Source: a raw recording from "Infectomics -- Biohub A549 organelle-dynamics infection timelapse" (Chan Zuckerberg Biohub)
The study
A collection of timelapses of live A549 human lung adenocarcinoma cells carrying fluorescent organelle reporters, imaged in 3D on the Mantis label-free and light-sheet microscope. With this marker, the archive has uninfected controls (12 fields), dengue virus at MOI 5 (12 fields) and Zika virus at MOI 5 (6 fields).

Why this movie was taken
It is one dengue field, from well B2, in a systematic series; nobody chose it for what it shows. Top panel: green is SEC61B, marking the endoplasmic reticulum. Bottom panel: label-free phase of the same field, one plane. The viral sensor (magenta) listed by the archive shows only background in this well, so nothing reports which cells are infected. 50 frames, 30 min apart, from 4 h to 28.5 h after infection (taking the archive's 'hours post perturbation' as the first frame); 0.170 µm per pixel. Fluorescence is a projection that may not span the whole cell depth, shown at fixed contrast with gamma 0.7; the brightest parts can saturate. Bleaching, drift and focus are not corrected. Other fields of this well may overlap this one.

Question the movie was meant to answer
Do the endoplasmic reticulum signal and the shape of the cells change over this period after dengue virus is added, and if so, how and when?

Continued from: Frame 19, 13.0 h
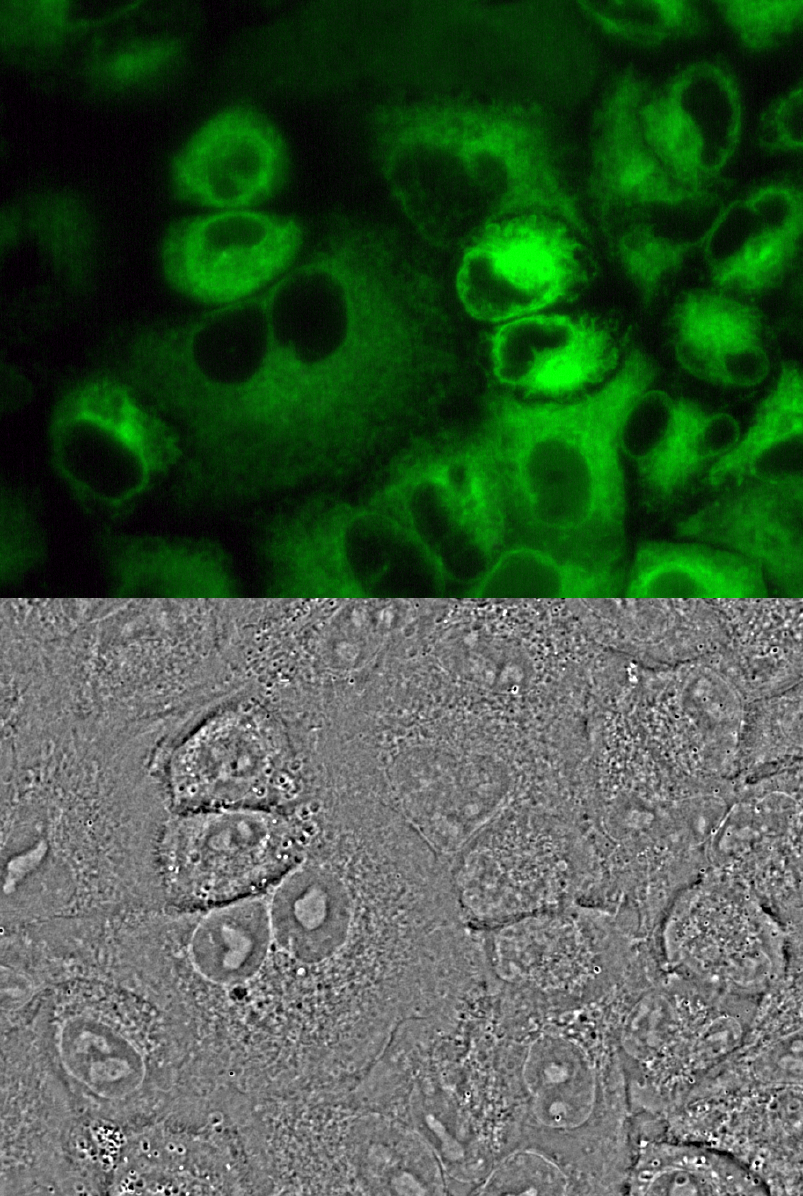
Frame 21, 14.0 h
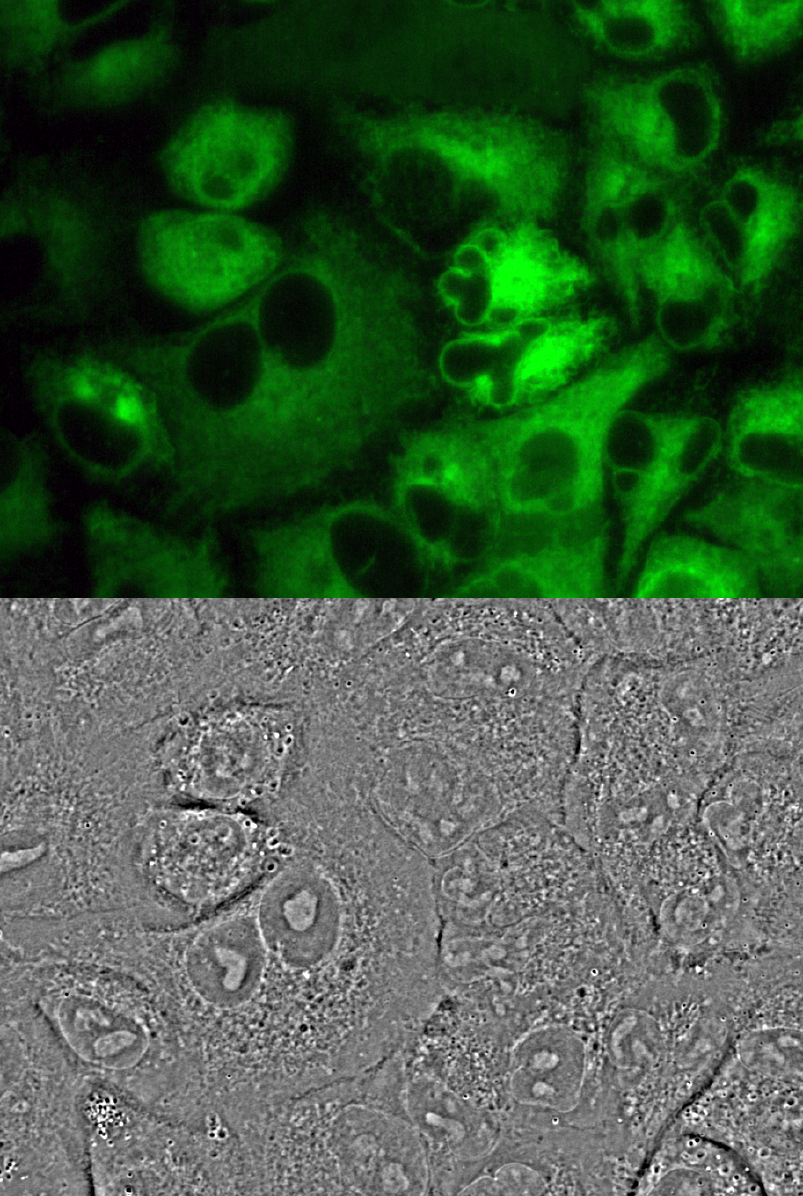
The brightest cell's daughters are in early G1, enlarging their nuclei and restoring nucleoli, which are visible in phase by 13.5 h. Their SEC61B-rimmed profiles change from curved to strongly lobed by 14 h; nuclear growth and membrane addition around an unevenly packed chromosome mass would fit, and the mother's nucleus was lobed too. Dense ER stays on one side of each nucleus, with tubules fanning into the spreading margin.

The rounded cell to their right also flattens by 13.5 h, its small nuclear profile becoming broad and notched. The cell below it keeps two main nuclear compartments and shows a small third by 14 h, either another lobe or a micronucleus.

In the cell at far left, the ER crescent beside the nucleus resolves into a few bright foci at 13.5 h that persist at 14 h. Dengue-induced membrane clustering is possible at this stage, but depth or ordinary ER folding could produce the same pattern. The slow left-of-centre pair remains compact; the lower daughter's fading nuclear profile probably reflects sampling depth.

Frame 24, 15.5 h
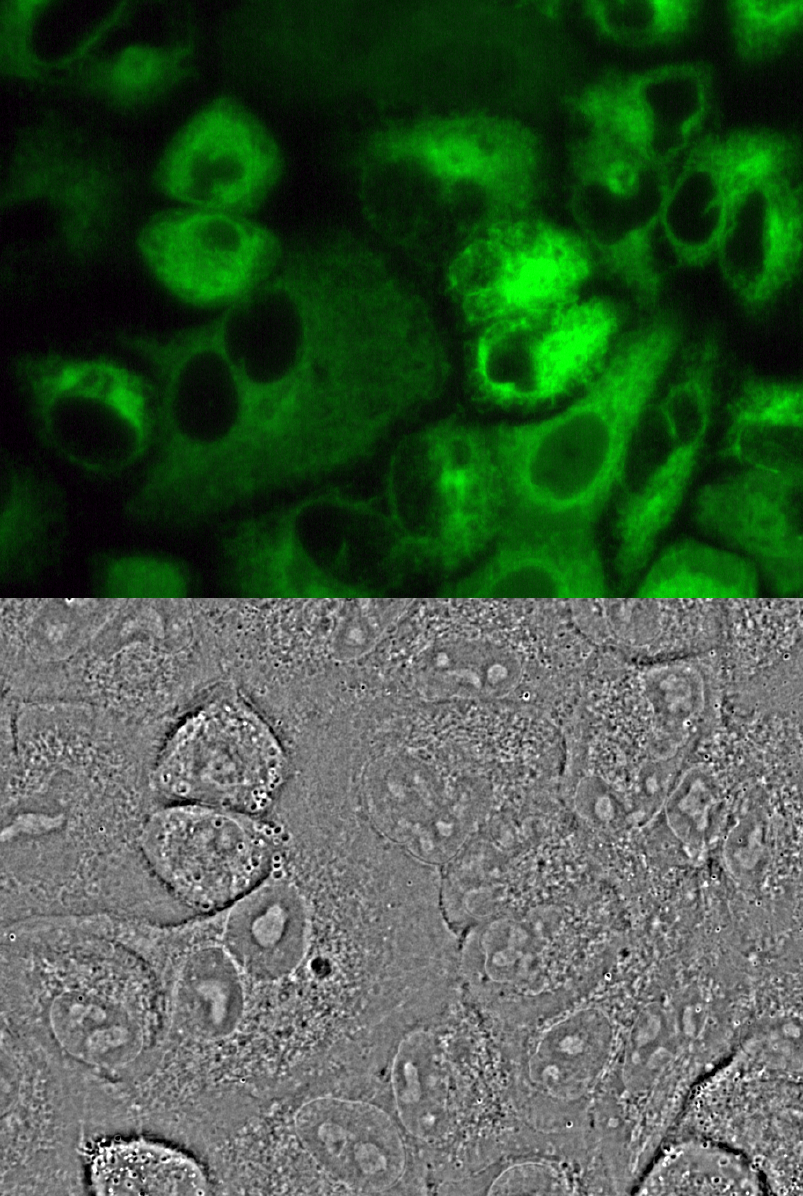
The brightest cell's daughters continue rebuilding interphase nuclei. The lower one changes from strongly lobed to a single broad, indented profile by 15 h, with nucleoli clear in phase by 14.5 h; continued nuclear expansion would explain this. The upper daughter keeps a cluster of ER-rimmed lobes until 15 h. At 15.5 h an ER mesh covers them, probably the network above or below the nucleus sampled after a depth shift, since nuclei elsewhere are veiled too.

To the right, one daughter of the fourth mitosis migrates upward between neighbours, its notched nucleus becoming an oval with a cleft. Its sister loses the small third compartment from 14.5 h, leaving lobe or micronucleus unresolved.

In the far-left cell, the ER foci are still separate and bright at 15 h; at 15.5 h an arch of ER joins them beside the nucleus, but the brighter focus remains. Clusters this stable are real local concentrations of membrane. In other work, flavivirus-infected cells build perinuclear ER clusters that grow and merge, mostly from about 16 h (PMC10754076), so an early viral cluster is possible, but ordinary juxtanuclear ER looks similar.

A cell at the lower-left edge becomes a sphere filled with SEC61B, with no nuclear outline, at 14.5–15 h, then broadens by 15.5 h. This probably is mitosis, although no sister is visible inside the field. The left-of-centre pair remains compact more than eight hours after dividing.

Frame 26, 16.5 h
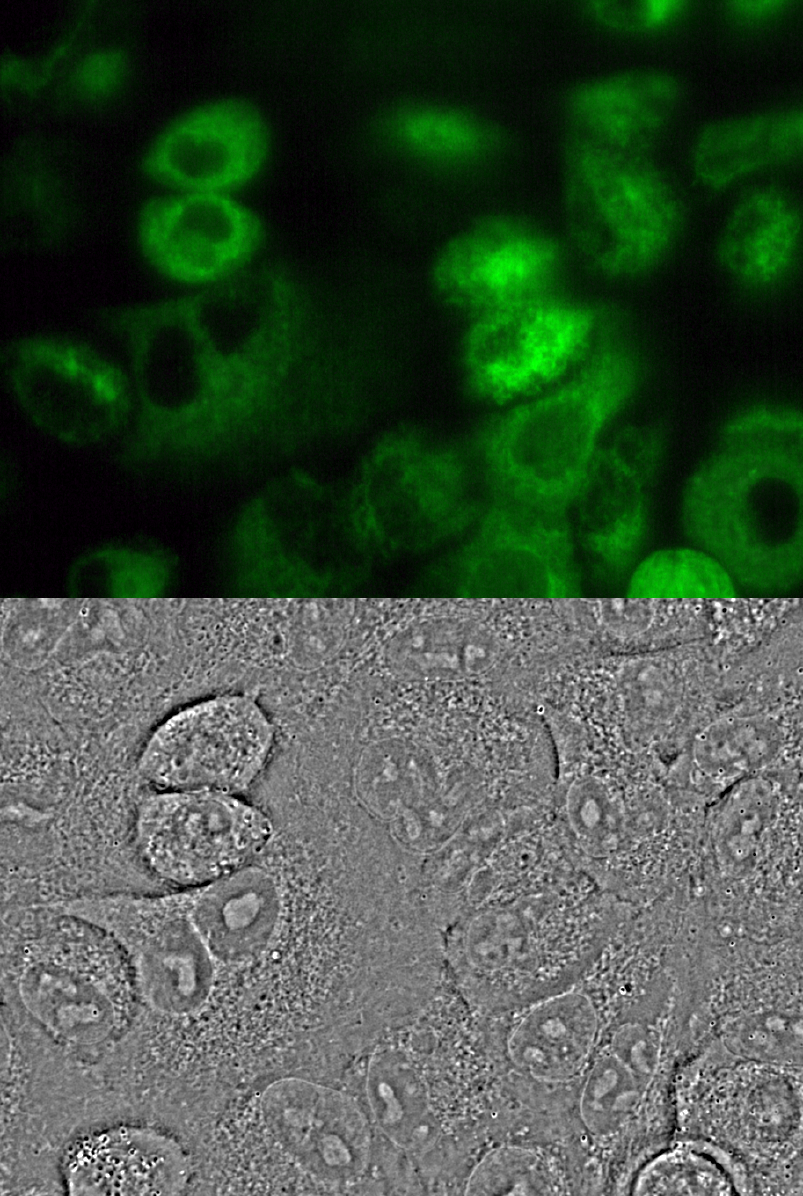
The flat cells have not lost their ER at 16.5 h. Their SEC61B signal and nuclear rims fade together while phase still shows intact nuclei and nucleoli, and taller cells stay clear, so the sampled depth has probably moved up again, as at 7 h. Dengue replication could be under way by now, but this dimming is not evidence of it.

At the lower-right edge, a tall cell becomes a smooth dome by 16 h and a sphere by 16.5 h, with SEC61B spread through nearly all of its visible part. Entry into mitosis is likely, though the cell is cut by the field edge and no division is visible.

The lower-left cell, spherical an hour earlier, is spreading again: by 16–16.5 h its ER curves around a dark nucleus and its phase edge softens. It has rounded, lost its nuclear outline and regained a nucleus within about two hours, as a dividing cell would, with a sister probably beyond the field edge.

At 16 h the brightest cell's upper daughter again shows scalloped, ER-rimmed lobes, so the mesh at 15.5 h was a sampling effect and its nucleus remains lobed or fragmented. The left-of-centre pair stays compact over nine hours after dividing, with ER ringing clear nuclei and no blebbing to suggest death.

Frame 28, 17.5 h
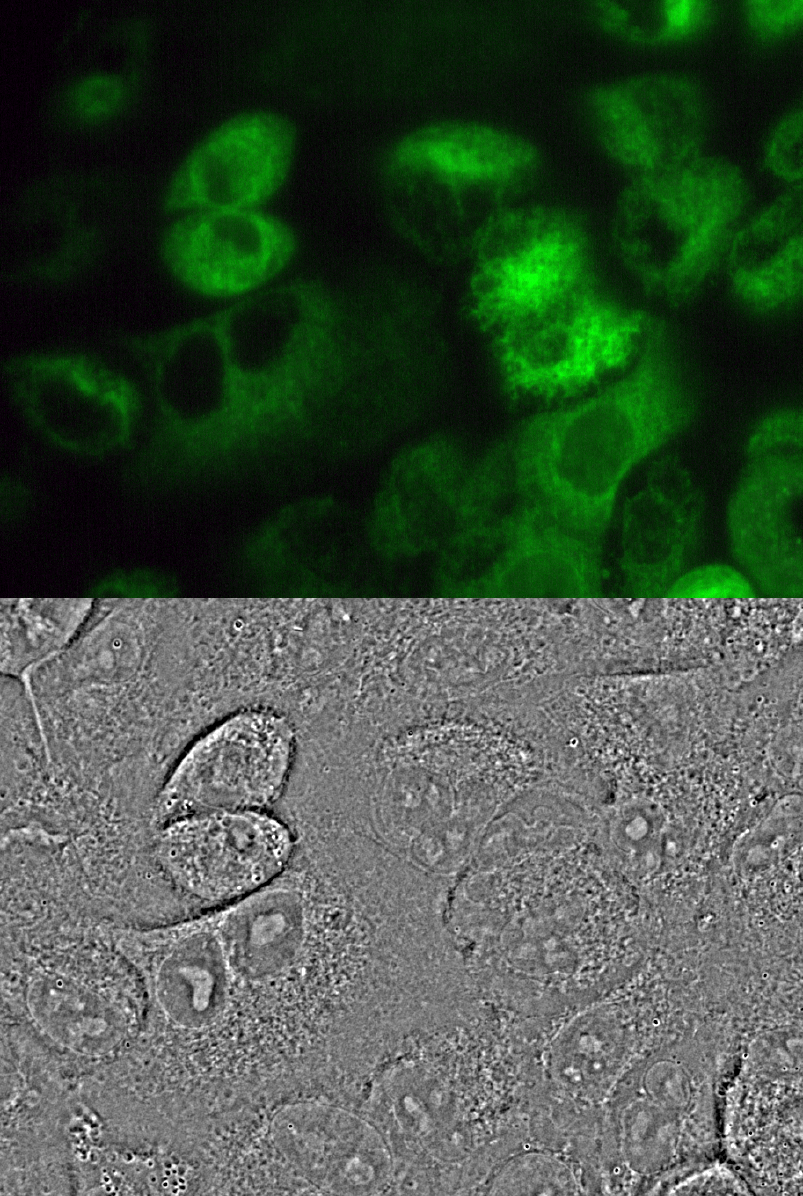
The ER network is still there: SEC61B dims further by 17 h, then returns across the flat cells by 17.5 h with nuclear rims sharp again. This reversal supports changing sampled depth rather than dengue-driven ER loss. The brightest cell's daughters have a frayed margin of ER tubules around denser perinuclear membrane, with no obvious lasting clusters. Such branching is expected where microtubule-based pulling extends the ER in spread cells.

Another cell is rounding, probably for mitosis. At the upper-left edge, a cell that is flat with a clear nucleus and nucleoli at 17 h is a steep-sided dome by 17.5 h, anchored by a straight retraction fibre. Its nuclear outline is gone and bright bars, probably condensed chromosomes, lie at its centre, so some cells are still cycling.

In the granular cell above the brightest pair, SEC61B fills a dense cap on one side of the nucleus, where phase also shows packed granules, with only sparse ER strands over the nucleus. Organelles have probably gathered there together, which could be ordinary polarity or an early infection effect.

The left-of-centre daughters remain compact over ten hours after division, although the upper one is more tapered. The rounded cell at lower right has not visibly divided, and the lower-left cell has flattened again.

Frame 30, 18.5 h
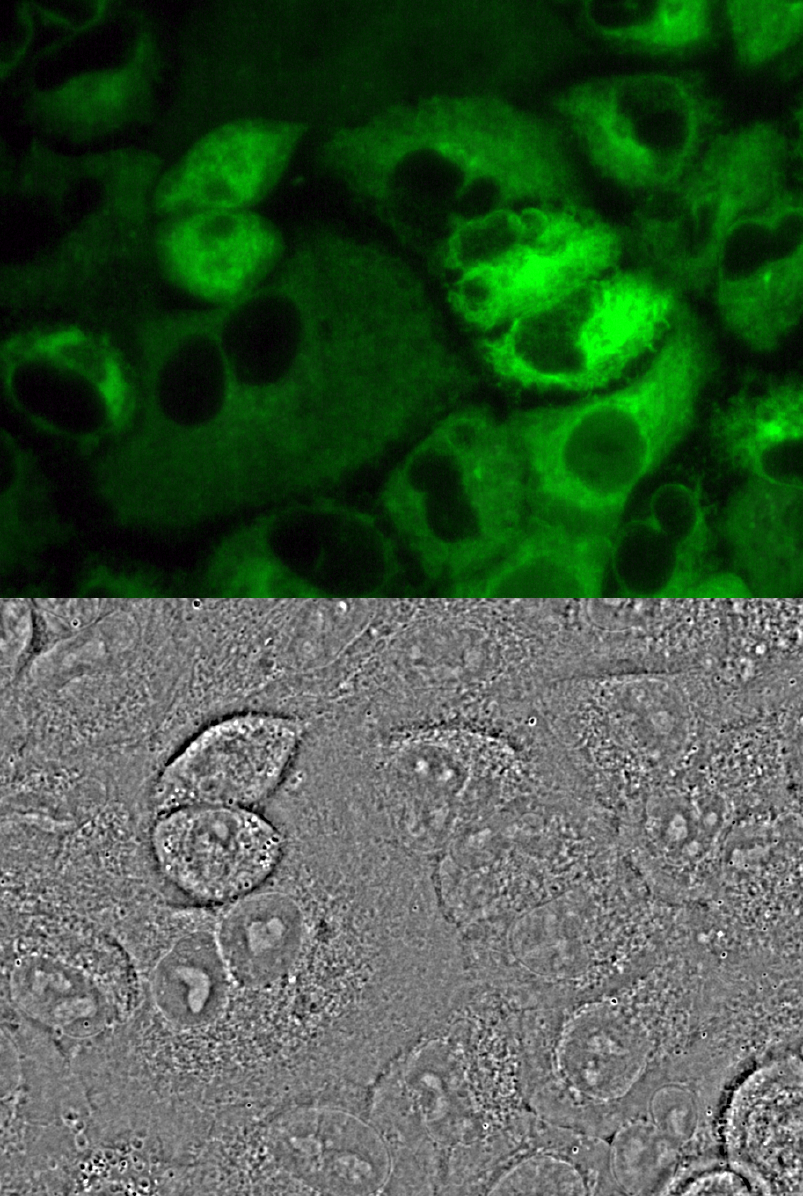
The cells keep a continuous, well-spread ER at 18.5 h, with no clear dengue-specific collapse. SEC61B extends farther into thin margins while nuclear interiors darken across the field from 18 h, so the sampled depth has probably moved back down rather than the ER expanding.

The rounded cell at the upper-left edge has most likely divided. By 18 h two steep-sided bodies separated by a cleft take its place, and by 18.5 h they are flattening, with no blebs. This adds another division well into the infection period, though both cells are cut by the field edge.

The broad cell below the compact pair still holds two nuclei in one ER sheet, each with its own nucleolus, as it has from the start, so it is binucleate.

In the granular cell above the brightest pair, SEC61B now reaches around both sides of the nucleus. This corrects the 17.5 h reading: the ER cap was partly the cell's taller region, although granules remain packed there.

The brightest lower daughter holds dense ER in its nuclear indentation; its sister keeps several small ER-rimmed compartments, supporting a lobed or fragmented nucleus. A bright ER patch beside a nucleus at the right edge could be early viral clustering, but one frame cannot distinguish that from depth. The left-of-centre pair stays compact over eleven hours after division, its upper member more pointed.

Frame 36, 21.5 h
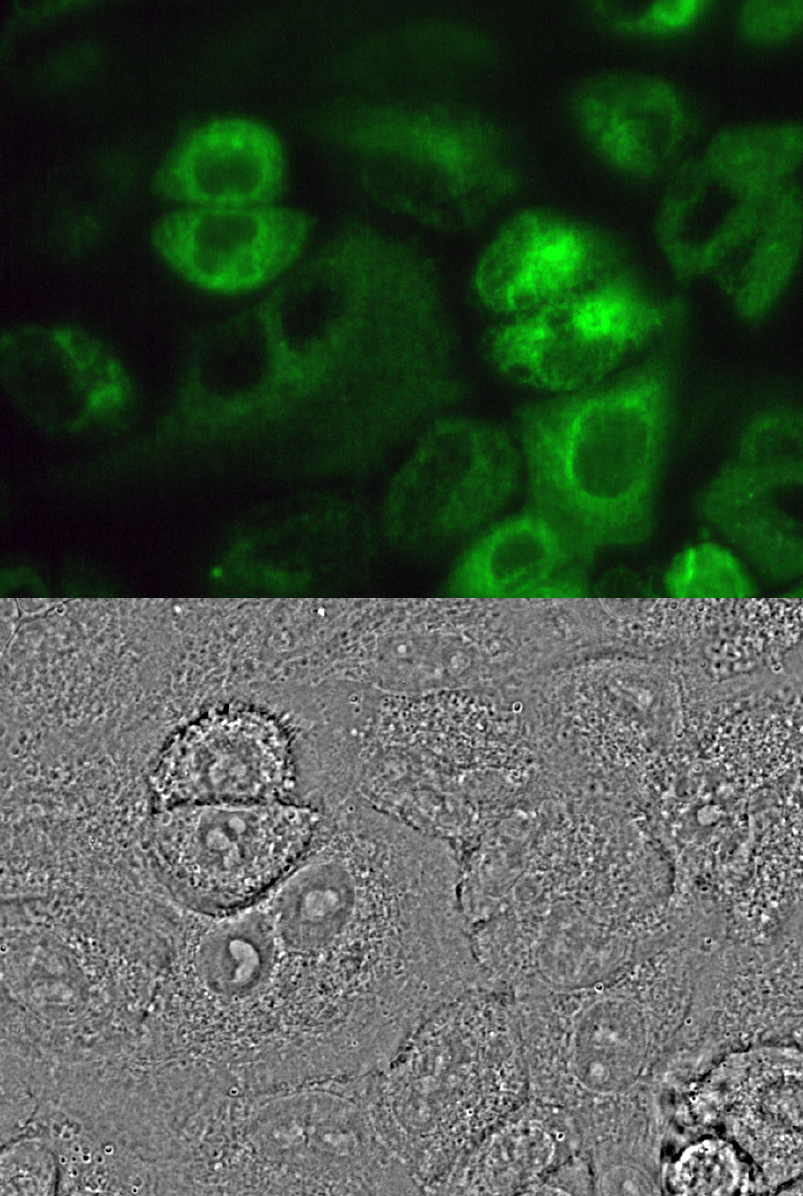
The ER still shows no field-wide dengue-type reorganisation, but nuclear architecture and one compact cell's surface change. In the brightest upper daughter, SEC61B outlines a fan of separate round compartments at 19–19.5 h, all facing the same dense ER mass; this supports a strongly lobed or fragmented nucleus. Its sister's dense ER sits in the cleft of a heart-shaped nucleus, so both probably keep ER gathered around a centrosomal region, as before.

The right-edge cell's bright ER patch persists through 21 h, so it was not a one-frame depth effect. A virus-induced membrane cluster is possible, but the uneven ER in the brightest pair seems inherited from division.

Between 21 and 21.5 h, the compact pair's upper cell loses its point and becomes scalloped, with nucleoli and ER-rimmed nucleus intact: retraction or early blebbing, not yet clearly death or mitosis. Flat cells' dimming at 21.5 h, while tall cells stay clear, again fits an upward depth shift.

At lower right, a small rounded cell fills with SEC61B and shows neither a clear nucleus nor division. It lies where a cell rounded up at 16–16.5 h; if it is the same cell, about five hours is far longer than the mitoses seen earlier, so stalled mitosis or failing adhesion is likely. Blurred, out-of-focus bodies beside it at 19–20.5 h may be blebs or drifting debris.

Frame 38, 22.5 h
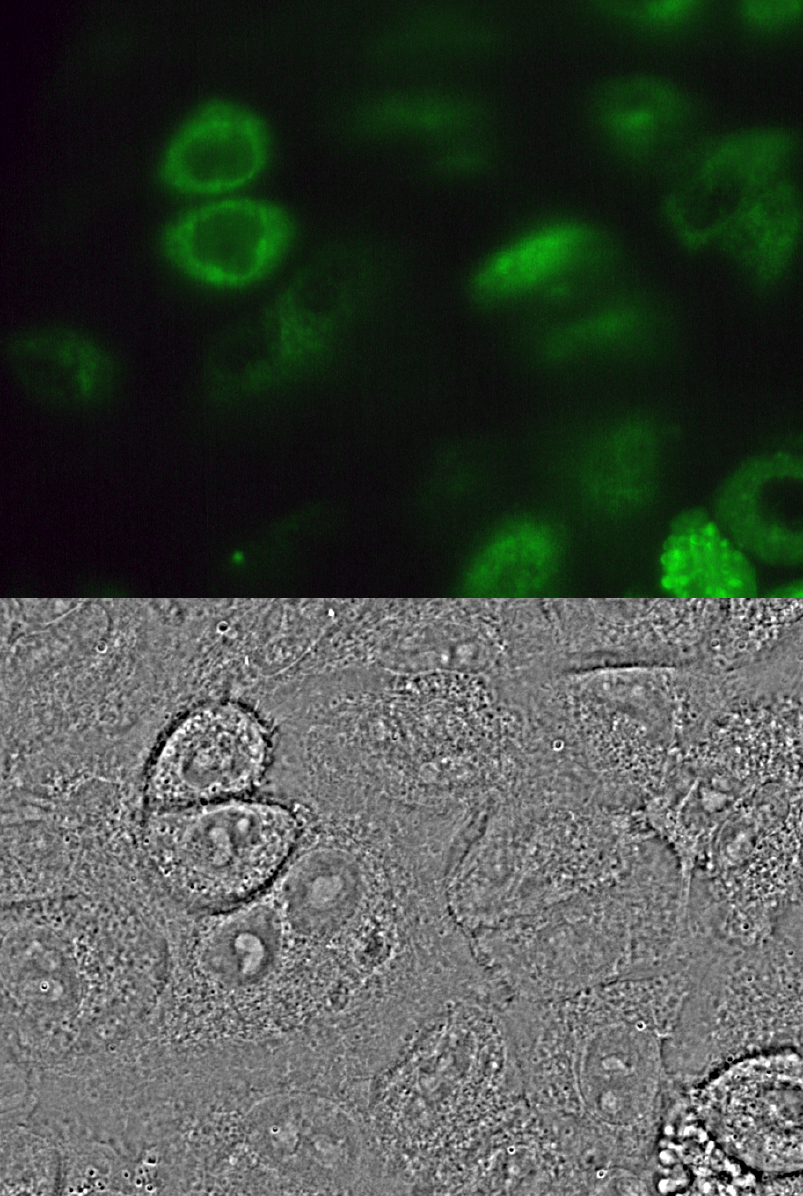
A small rounded cell at the lower-right edge is most likely dying by apoptosis. SEC61B fills a smooth body at 21.5 h, then a cluster of knobs by 22 h that persists at 22.5 h, while phase shows grape-like blebs and no nucleus. In apoptosis elsewhere, caspase-cleaved ROCK1 drives actomyosin contraction that pushes the surface into such blebs (PMC8087448). The cell had stayed round for hours without visibly dividing, so a failed mitosis is one possible route to this death. Dengue could be the cause, but one unmarked death cannot establish that. Its larger round neighbour has an ER-rimmed nucleus and nucleoli at 22.5 h, so it is not in mitosis, and it is not blebbing.

The compact pair's upper cell regains a smoother edge while its nucleus stays intact, favouring retraction over early death. At upper right, a cell draws into a star shape with a thin trailing process by 22.5 h, perhaps retracting from its neighbours.

Flat cells' ER fades further, the brightest pair blurring into caps, yet phase shows them spread and intact: this still fits rising sampled depth, not ER loss.

